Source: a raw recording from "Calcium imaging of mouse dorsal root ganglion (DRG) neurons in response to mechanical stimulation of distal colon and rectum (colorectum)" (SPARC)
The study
The authors image dorsal root ganglia (DRGs), T12 to S1, kept alive ex vivo and still connected to the mouse colorectum, to map sensory neurons responding to mechanical and chemical stimulation of the gut. This is one recording of many, not chosen for what it shows, and may be uneventful.

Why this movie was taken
It records the S1 DRG of mouse 20200312 (female, 21.7 weeks, zymosan group; treatment not detailed here). From the file name, the stimulus is probably graded colorectal distension (15 to 60 mmHg); onset times are not recorded. VGLUT2 sensory neurons express GCaMP6f, brighter when calcium rises; only a small share of a ganglion's neurons serve the colon. Top: widefield fluorescence, reduced in size. Bottom: the same field aligned, showing each spot's rise over its baseline relative to its surroundings (black none, white 4%), lightly smoothed in space and time. It hides field-wide changes; movement, focus shifts or drifting debris can light it up, and rings or crescents during shifts are probably dust. One contrast for the whole movie. 175 frames, 0 to 34.8 s, one in 12 of 2100 kept, so brief events may be missed. Scale unknown; the record's pixel size and frame rate do not fit this file.

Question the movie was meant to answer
Do any neurons in this ganglion change their calcium signal during the recording, and if so which and when?

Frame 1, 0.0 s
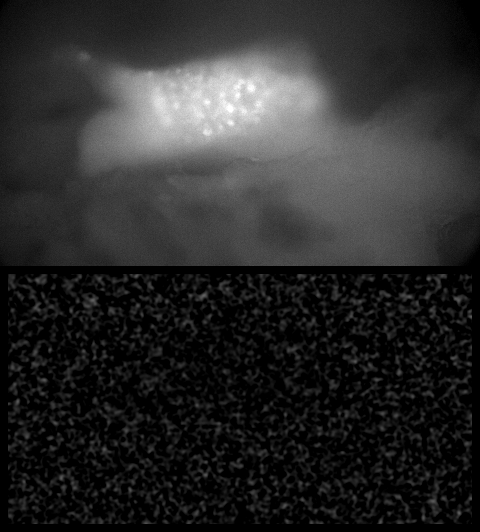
The S1 dorsal root ganglion holds the cell bodies of sensory neurons that link the pelvic organs, colorectum included, to the sacral spinal cord. Each neuron sends one axon branch to the periphery and one to the cord. When the gut wall stretches, mechanically gated channels in colonic endings depolarise them, and spikes travel along the axon and can invade the soma, where voltage-gated channels admit calcium. GCaMP6f in the VGLUT2 neurons binds that calcium and brightens, so the soma reports firing that began in the gut. If distension is the stimulus, as the file name suggests, the test is which few neurons respond; zymosan, used in other work to sensitise colonic afferents, could lower their thresholds.

Several dozen somata stand out in a cluster at the ganglion's centre, over a hazy glow from out-of-focus cells and tissue, and the ganglion tapers at one end into what is probably a nerve or root. Their unequal brightness probably reflects differences in GCaMP expression, depth and resting calcium, so a bright cell is not necessarily a firing one. The change map shows only fine noise, with no soma-sized rise over the cluster, so the neurons appear to be at rest, with no detectable response yet.

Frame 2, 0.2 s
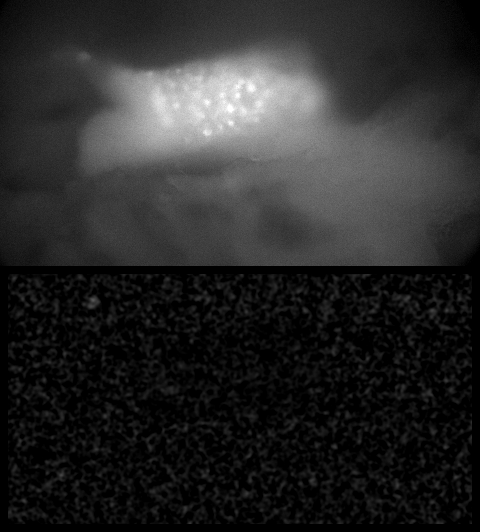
The ganglion's neurons remain at rest: over this fifth of a second no soma in the central cluster rises above its surroundings, and the same cells keep the same relative brightness. GCaMP6f in a soma typically takes tens to hundreds of milliseconds to climb after a burst of spikes, so a neuron that had only just begun firing might not show yet. Either the gut has not been stretched enough to drive these cells, or few of them serve the colon.

The only spot that stands out in the change map was already faintly present at the start. It lies in the dark background just beyond the tapering, nerve-like end, away from the cell bodies, where the fluorescence is so dim that a small movement makes a large percentage change. It is therefore more likely slight movement of tissue or a particle than a neuron; a flicker at the same site in other recordings of this ganglion argues against freely drifting debris. The general fading of the map's grain is noise, probably from the temporal smoothing, and does not mean that calcium fell.

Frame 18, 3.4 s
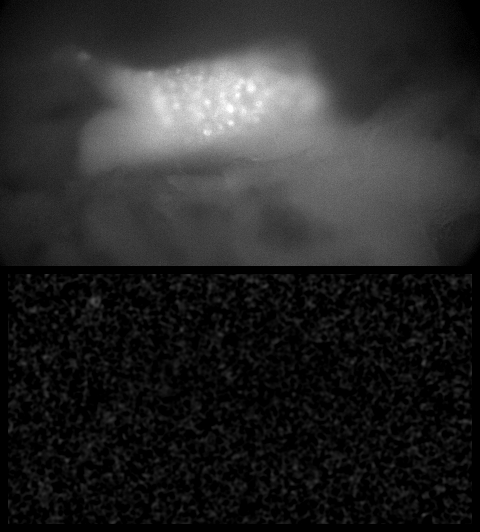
The ganglion's neurons stay quiet for another three seconds: the cluster's somata keep their relative brightness, and none develops a lasting, soma-sized rise above the noise in the change map. This is much longer than GCaMP6f's rise time, so indicator lag can no longer explain the silence. A strong burst beginning around the last note should have shown by now. In earlier work on such ganglia even single spikes usually raised GCaMP6f by more than 3% [PMC6513768], so only deep or weakly expressing cells could fire sparsely unseen. Either the colon has not yet been stretched past these cells' thresholds, or none of the neurons in focus serves the stretched region. A neuron firing steadily since the start could also go unseen, because its raised calcium may be part of its baseline.

The faint spot beyond the nerve-like end flickers and shifts slightly without building up or decaying as a calcium transient would. This supports slight movement in dim background over a neuron.

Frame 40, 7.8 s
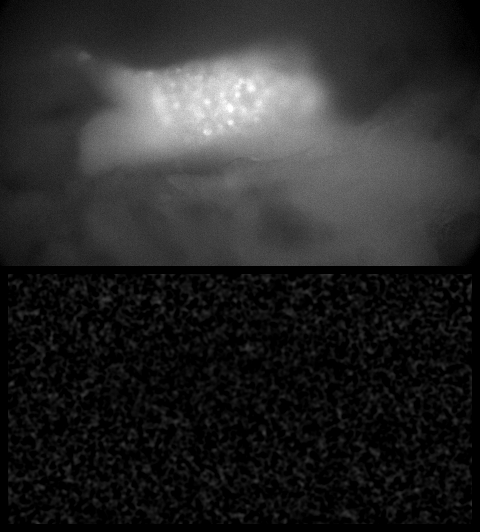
One neuron has fired briefly, giving the recording's first calcium transient, and has recovered by the end of the interval. A compact, soma-sized rise appears abruptly at 5.2 s near the edge of the central cluster. In the widefield view its soma brightens by about 4.6%, many times the noise, then fades smoothly with a time constant near 0.8 s and is lost by about 6.6 s, always in one place while its neighbours stay quiet. That fast rise and slower decay fit spikes invading the soma and opening calcium channels; a passing particle or tissue shift should not decay in place like this.

In earlier work on such ganglia, a single spike usually raised GCaMP6f by more than 3% and cleared in 1 to 2 s [PMC6513768], so this was probably one or a few spikes. It could mark the first stretch of the gut or be spontaneous. The other somata keep their relative brightness, and the faint patch over the cluster at 7.8 s barely exceeds the noise.

The spot beyond the nerve-like end strengthens, vanishes, returns weakly and fades without this shape, which still fits slight movement better than a cell.

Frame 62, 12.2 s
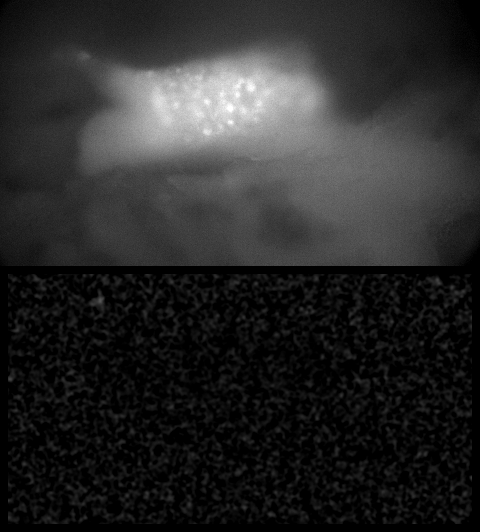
The ganglion's neurons stay quiet through these four seconds. The central somata keep their relative brightness, none builds a GCaMP6f rise, and the neuron that fired at 5.2 s remains at baseline. A stretch-sensitive afferent usually keeps firing, perhaps with some adaptation, while the gut wall is held distended, so one brief discharge followed by some six seconds of silence does not look like sustained drive. It could be a brief response to a change in stretch, or spontaneous firing. The other neurons have probably not been stretched past threshold, or do not serve the colon. Sparse spiking in deep or dim cells remains possible, so this is no measure of what zymosan has done to excitability.

The only repeated signal still lies beyond the nerve-like end, waxing and waning with small shifts and strengthening again at 12.2 s. Because it keeps returning to nearly the same place, freely drifting debris seems less likely than a tethered or slightly moving structure. No cell body is visible there, and the dim background exaggerates small percentage changes.

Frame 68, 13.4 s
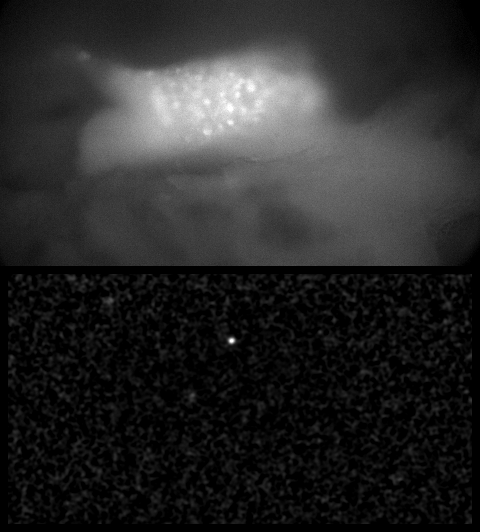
The neuron that fired briefly at 5.2 s has fired again, this time more strongly. A compact, soma-sized rise appears between 12.6 and 12.8 s at exactly the same place toward one edge of the central cluster. It strengthens by 13.0 s and holds its place through 13.4 s, while neighbouring somata show no matching rise. An abrupt onset in one stationary cell, repeated after seven seconds of quiet, fits spikes invading the soma and opening calcium channels. A passing particle should have moved on, and a focus shift should have affected its neighbours.

The change map stays near its 4% ceiling, but in the widefield view the soma peaks about 8% up near 13.2 s, against under 5% at 5.2 s, and has already begun to fall by 13.4 s. More spikes in quick succession would explain the larger load. If the colon is being distended, this cell may be an afferent excited by rising stretch, but without stimulus timing spontaneous firing remains possible.

A fainter patch at the cluster's opposite edge at 13.4 s could be a second neuron, but it has not yet persisted.

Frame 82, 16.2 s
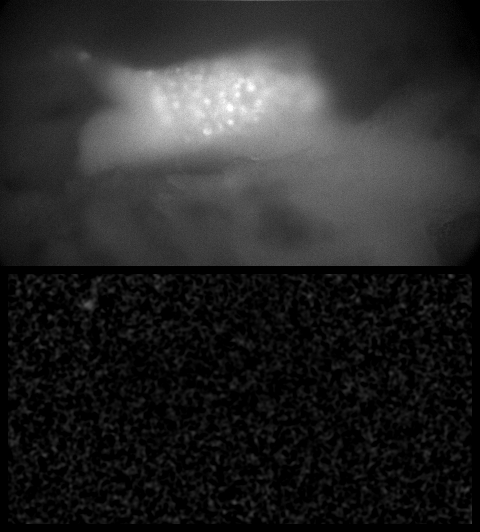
The neuron that began firing near 12.7 s has stopped or nearly stopped, and its soma is clearing the calcium. Its GCaMP6f signal is still strong at 13.8 s, dims clearly by 14.4 s, is faint at 14.8 s and is lost in the noise of the map by 15.8 s, without moving. In the widefield view the fall has a time constant of about 1.5 s. This fast rise and slower, smooth fall is the shape of a calcium transient. Membrane pumps, the endoplasmic reticulum and mitochondria probably remove the calcium, and the indicator's own unbinding adds to the lag.

The decay favours a short burst over continued firing. If the colon is still distended, this could be a rapidly adapting afferent; a brief stimulus or spontaneous burst would look similar.

A second neuron, at the cluster's opposite edge, also fires. Its signal rises from 13.4 s, peaks at 13.6 to 13.8 s and fades over about half a second in one place, reaching roughly 3% in the widefield view. That is about what one or a few spikes produce in such cells [PMC6513768]. It starts over half a second after the first neuron, so the two are not simultaneous. By 16.2 s no soma shows a clear rise, and only the shifting spot beyond the nerve-like end returns.

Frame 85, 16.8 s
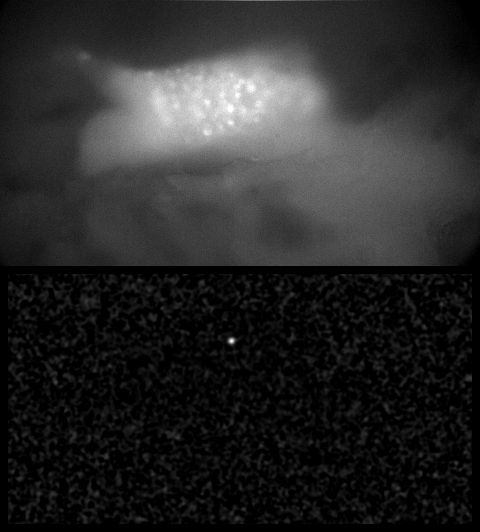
The neuron that fired at 5.2 s and 12.7 s has fired again, and its soma has just filled with calcium. The GCaMP6f signal is absent at 16.2 s and strong at 16.6 s, at the same place near the edge of the central cluster. In the widefield view the soma jumps by about 6% between 16.4 and 16.6 s and is already slightly lower at 16.8 s; the map's slower climb comes from its temporal smoothing. Spikes packed into a fraction of a second would produce such a step. Neighbouring somata stay dark, which argues against a tissue shift and for one cell's own activity.

A third discharge from one cell suggests bursting or renewed stimulation more than a chance event. Its interval has shortened from about seven seconds to about four, which could follow increasing stretch, gut contractions or irregular spontaneous firing.

The spot beyond the nerve-like end fades as this soma brightens, so the two signals appear unrelated.

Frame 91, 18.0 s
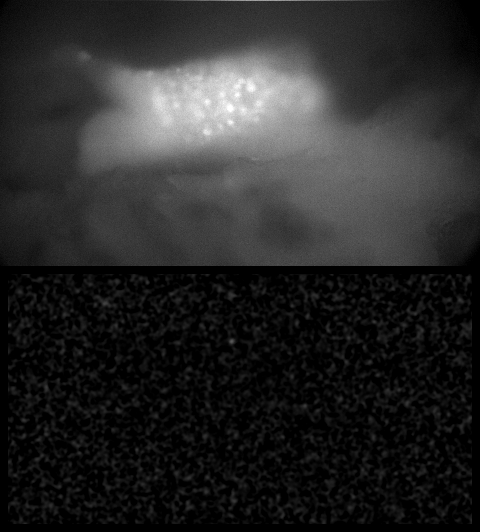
The neuron that fired near 16.5 s has stopped or nearly stopped firing, and its soma has cleared most of the added calcium. In the widefield view its GCaMP6f signal peaked near 7% by 16.6 to 16.8 s, drops fastest until about 17.4 s, then fades more slowly to about 2% at 18.0 s, where the map shows only a weak remnant. The signal stays in one place and neighbouring somata show no matching change, so the whole rise and fall looks like a true calcium transient in one cell.

The map held a strong signal for only about half a second, compared with nearly a second in this cell's event near 12.7 s, and the peak is slightly lower, which suggests a shorter burst with fewer spikes. The rate of fall is similar in both, as expected if the same calcium extrusion and indicator unbinding set the tail. Brief firing fits a rapidly adapting afferent, a short stimulus or spontaneous activity; it argues against a steady discharge to held distension. No other soma joins in, so there is no sign of a population response.

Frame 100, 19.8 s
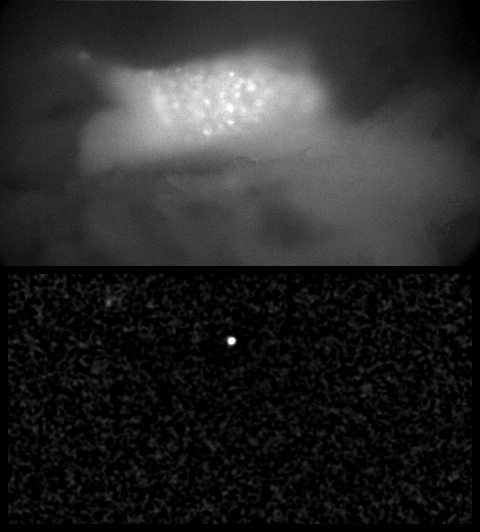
The neuron that fired near 16.5 s is firing again, in a stronger and longer burst, and its soma is filling with calcium. The remnant of its last GCaMP6f transient is near the noise until 18.6 s. The signal re-emerges in the same place at 18.8 s, is strong by 19.0 s, and sits at the map's 4% ceiling from 19.2 to 19.8 s. The widefield view is not clipped: there the soma climbs for about a second, from under 2% at 18.6 s to about 14% at 19.8 s, nearly twice its 13.2 s peak. The earlier events jumped up within a few tenths of a second, so this longer climb suggests a train of spikes whose calcium adds up.

Two bursts starting a little over two seconds apart show that this neuron recovers quickly and can be re-excited. A further rise in stretch or a gut contraction could drive it, but spontaneous bursting is equally possible. The earlier case for a single brief, rapidly adapting response is weakened. No neighbour joins in, so this remains one cell's activity.

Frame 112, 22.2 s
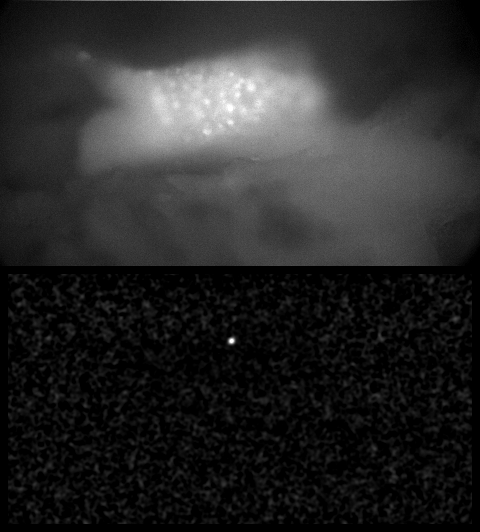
The neuron that resumed firing near 18.8 s is now firing less or has stopped, and its soma is slowly clearing a much larger calcium load than any of its earlier bursts left. Its GCaMP6f signal stays at the map's ceiling in one place, but the saturated spot is widest around 19.8 to 20.2 s and shrinks steadily through 22.2 s. In the widefield view, which is not clipped, the soma falls from about 14% to about 7% over the same time.

The signal has stayed strong for about three seconds, against half a second in this cell's last transient, and it falls at less than half the earlier rate relative to its height. More spikes in a longer train could explain this if a heavy load slows recovery, but a tapering discharge may also be slowing the fall, so the end of firing cannot be dated. A stronger stretch could recruit such a response, but spontaneous bursting is not excluded. No other soma responds; the flicker beyond the nerve-like end comes and goes independently.

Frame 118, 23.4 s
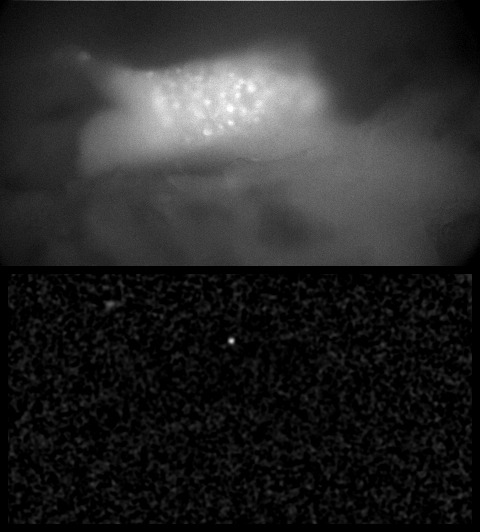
The neuron that resumed firing near 18.8 s is still clearing calcium, with no sign of another strong burst. Its GCaMP6f signal shrinks and dims in one place and drops below the map's 4% ceiling by 23.0 s, while in the widefield view its soma fades from about 7% to 5%. A sizeable new burst should have interrupted this fall.

The signal remains strong more than three seconds after its peak, whereas the 16.5 s transient lost most of its height in little over one second. The larger load itself could explain part of this. In other work on sensory neurons, long spike trains gave transients with a plateau in their decay, and mitochondrial uptake contributes to recovery from large calcium loads [PMC6709205]. Sparse residual firing could look the same, so this isn't yet evidence of a sustained response to distension.

No neighbouring soma joins in. The spot beyond the nerve-like end returns from 22.6 s as this neuron's signal falls, again independently.

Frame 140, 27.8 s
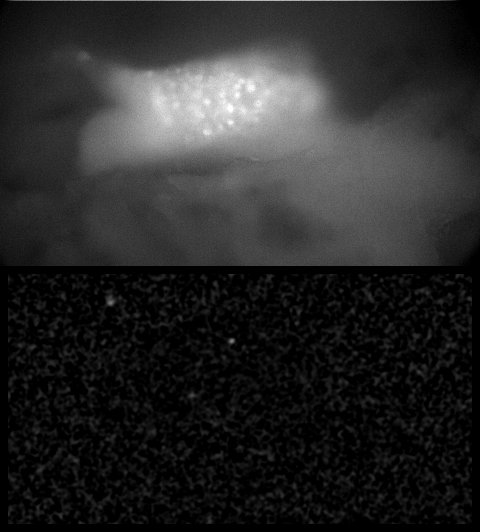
The neuron that resumed firing near 18.8 s has fired at least twice more before finishing its recovery, and is now clearing the new calcium. Its GCaMP6f signal falls until 24.0 s, then in the widefield view jumps from about 4% to 9% by 24.4 s. It sinks to about 5% by 25.2 s and climbs again to 9% by 25.8 s, before fading to between 3 and 4% at 27.8 s, always in the same place. Passive clearance cannot produce either rebound, so two separate volleys about a second apart probably reopened calcium channels in the soma. Each step is about the size of this cell's 5.2 s transient, so a few spikes, or even one, could suffice.

From 23.0 to 24.0 s the signal falls with a time constant near 1.8 s, faster than over the preceding seconds, and the fall after 25.8 s is similar at about 2 s. Sparse spikes may therefore have slowed the earlier decline until about 23 s, though a heavy load handled by mitochondria isn't excluded. Irregular, repeated firing could follow gut contractions or distension, or arise spontaneously.

A faint spot at the cluster's opposite edge is emerging at 27.8 s, at the same place as the second neuron's transient near 13.6 s.

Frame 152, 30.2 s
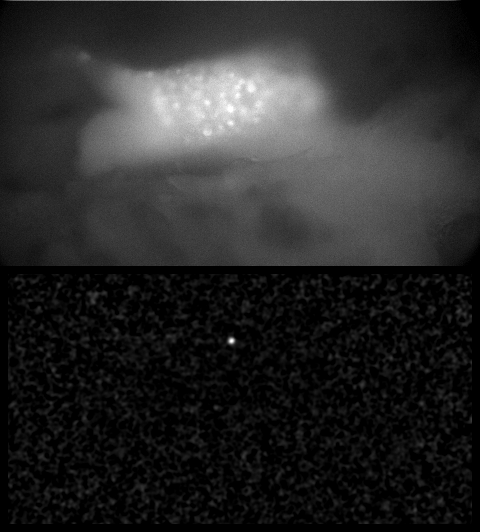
The neuron last seen recovering has fired another burst, after clearing most of the calcium from the ones before. Its GCaMP6f signal sinks almost to the map's noise by 28.6 s, rises sharply at 29.0 s in the same place, peaks near 11% in the widefield view at 29.2 s and falls to about 6% by 30.2 s. That rise, within 0.4 s, fits a fresh volley of spikes admitting calcium, and the fall, with a time constant near 2 s, fits clearance. This cell has now loaded calcium at about 5.2, 12.7, 16.5, 18.8, 24.3, 25.5 and 28.9 s. These irregular gaps suggest repeated excitation, by gut contractions or spontaneous activity, more than one steady discharge.

The second neuron, at the cluster's opposite edge, also fires again. Its signal strengthens by 28.0 s, peaks near 28.2 s at roughly 3% and is lost by about 29.0 s, at the very place where it fired near 13.6 s. Two similar transients in one fixed spot make it a real neuron, firing perhaps one or a few spikes each time. It follows the first neuron's onset by over half a second in the first case and leads it by about a second here, so the two are not driven in step.

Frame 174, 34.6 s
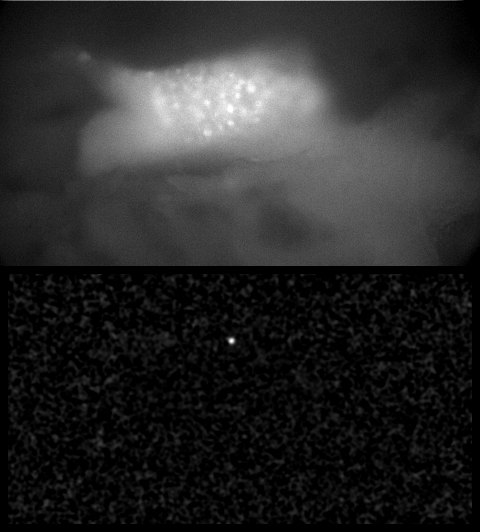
The neuron that fired near 28.9 s fires at least twice more, so its soma never clears its calcium. In the widefield view its GCaMP6f signal falls to between 4 and 5% by 30.8 s, jumps to 9% at 31.0 s, falls again to just under 6% by 32.0 s, then jumps back to 9% at 32.2 s. It climbs further to about 11% near 33.0 s and declines to about 6% by 34.6 s, always in the same place. Each jump needs new calcium entry, probably from one or a few spikes, and the slower rise to 33.0 s suggests several more. Between jumps the soma recovers at about its usual rate, so this is repeated brief firing with calcium adding up, not a plateau held by steady discharge.

The jumps now come only one to two seconds apart, closer than most of the earlier ones. Increasing stretch could do this, but so could spontaneous activity.

No neighbour joins in, the second neuron does not return, and the spot beyond the nerve-like end flickers independently. So one neuron fires strongly and repeatedly, and a second fires weakly twice in the recording; without stimulus timing, neither cell's link to distension nor any zymosan effect can be judged.

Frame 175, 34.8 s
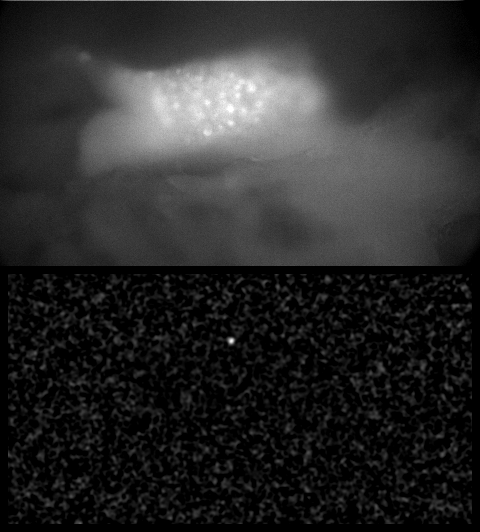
The responding neuron ends the recording with its soma still loaded with calcium. Its GCaMP6f signal holds the same place and nearly the same strength as at 34.6 s, about 6% above baseline in the widefield view, and any slight dimming is within the noise. Two tenths of a second is too short to tell slow clearance from clearance partly offset by residual spikes. The last clear sign of calcium entry is the rise that peaked near 33 s.

Neighbouring somata stay quiet, and the second neuron does not reappear. The coarser grain across the whole map is probably weaker temporal smoothing at the movie's end, not a ganglion-wide calcium rise.

The recording stops before this cell recovers, so whether its discharge would have ended, or outlasted a distension, remains unknown.

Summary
Sensory neurons in the S1 ganglion carry signals from the pelvic organs to the spinal cord. Spikes reaching a soma can open calcium channels, and GCaMP6f reports the calcium that enters. One neuron at the edge of the cluster produces nearly all the activity. It gives a brief transient at 5.2 s (about 5% in the widefield view), a larger one near 12.7 s (8%) and another near 16.5 s (7%), recovering largely or fully each time. From 18.8 s it fires longer, peaking near 14% at 19.8 s. It then reloads at about 24.3, 25.5, 28.9, 31.0 and 32.2 s before clearing, and is still about 6% up at 34.8 s. A second neuron, at the opposite edge, gives two weak transients of about 3%, near 13.6 and 28.2 s. All other somata in focus stay quiet. The flicker beyond the nerve-like end moves back and forth among a few sites, and its main site also flickers in other recordings of this ganglion, so slight movement of a fixed, dim structure is likelier than drifting debris.

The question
Yes: two neurons change their calcium signal, one strongly and repeatedly from 5.2 s, the other weakly and twice. Each repeats at one fixed place with a fast rise and slower fall while its neighbours stay quiet, which makes movement or debris unlikely. The cause is not shown. Stimulus times are missing, and in a recording of the same field labelled as mucosal shear the first soma also fires repeatedly, reaching about 13%, and the second gives a weak transient. In earlier work S1 colorectal afferents responded to distension or to shear, but none to both [PMC6513768]. Spontaneous or unrelated firing is therefore a serious alternative to a distension response. Deep, steady or field-wide activity would be missed.

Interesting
1. The main neuron moves from isolated transients to firing so frequent that its calcium adds up. Several steps, of 3 to 6%, are near the size of single-spike signals reported in such ganglia, usually above 3% [PMC6513768], so modest spike numbers may suffice. I am confident of the pattern, not of the spike counts or cause. Full-rate traces with synchronised pressure, and recordings without any stimulus, would help.

2. After the largest burst calcium falls slowly, with a time constant of about 3.4 s, against 0.8 to 1.5 s for the earlier transients and about 2 s for most later ones; it falls faster from 23.0 to 24.0 s. Sparse residual spikes could have slowed it, or the large load itself could tax the pumps and mitochondria. My confidence is moderate, and the uncertain frame rate affects all these times. Simultaneous spike recording would test the first explanation; blocking mitochondrial uptake, the second.

3. The second neuron's transients come after the first neuron's onset in one case and before it in the other, so the two do not fire in step. They may have different thresholds or receptive fields, or fire spontaneously. I am confident that it is a neuron, but not of its role. Repeated distensions and local probing of the colon could test this.

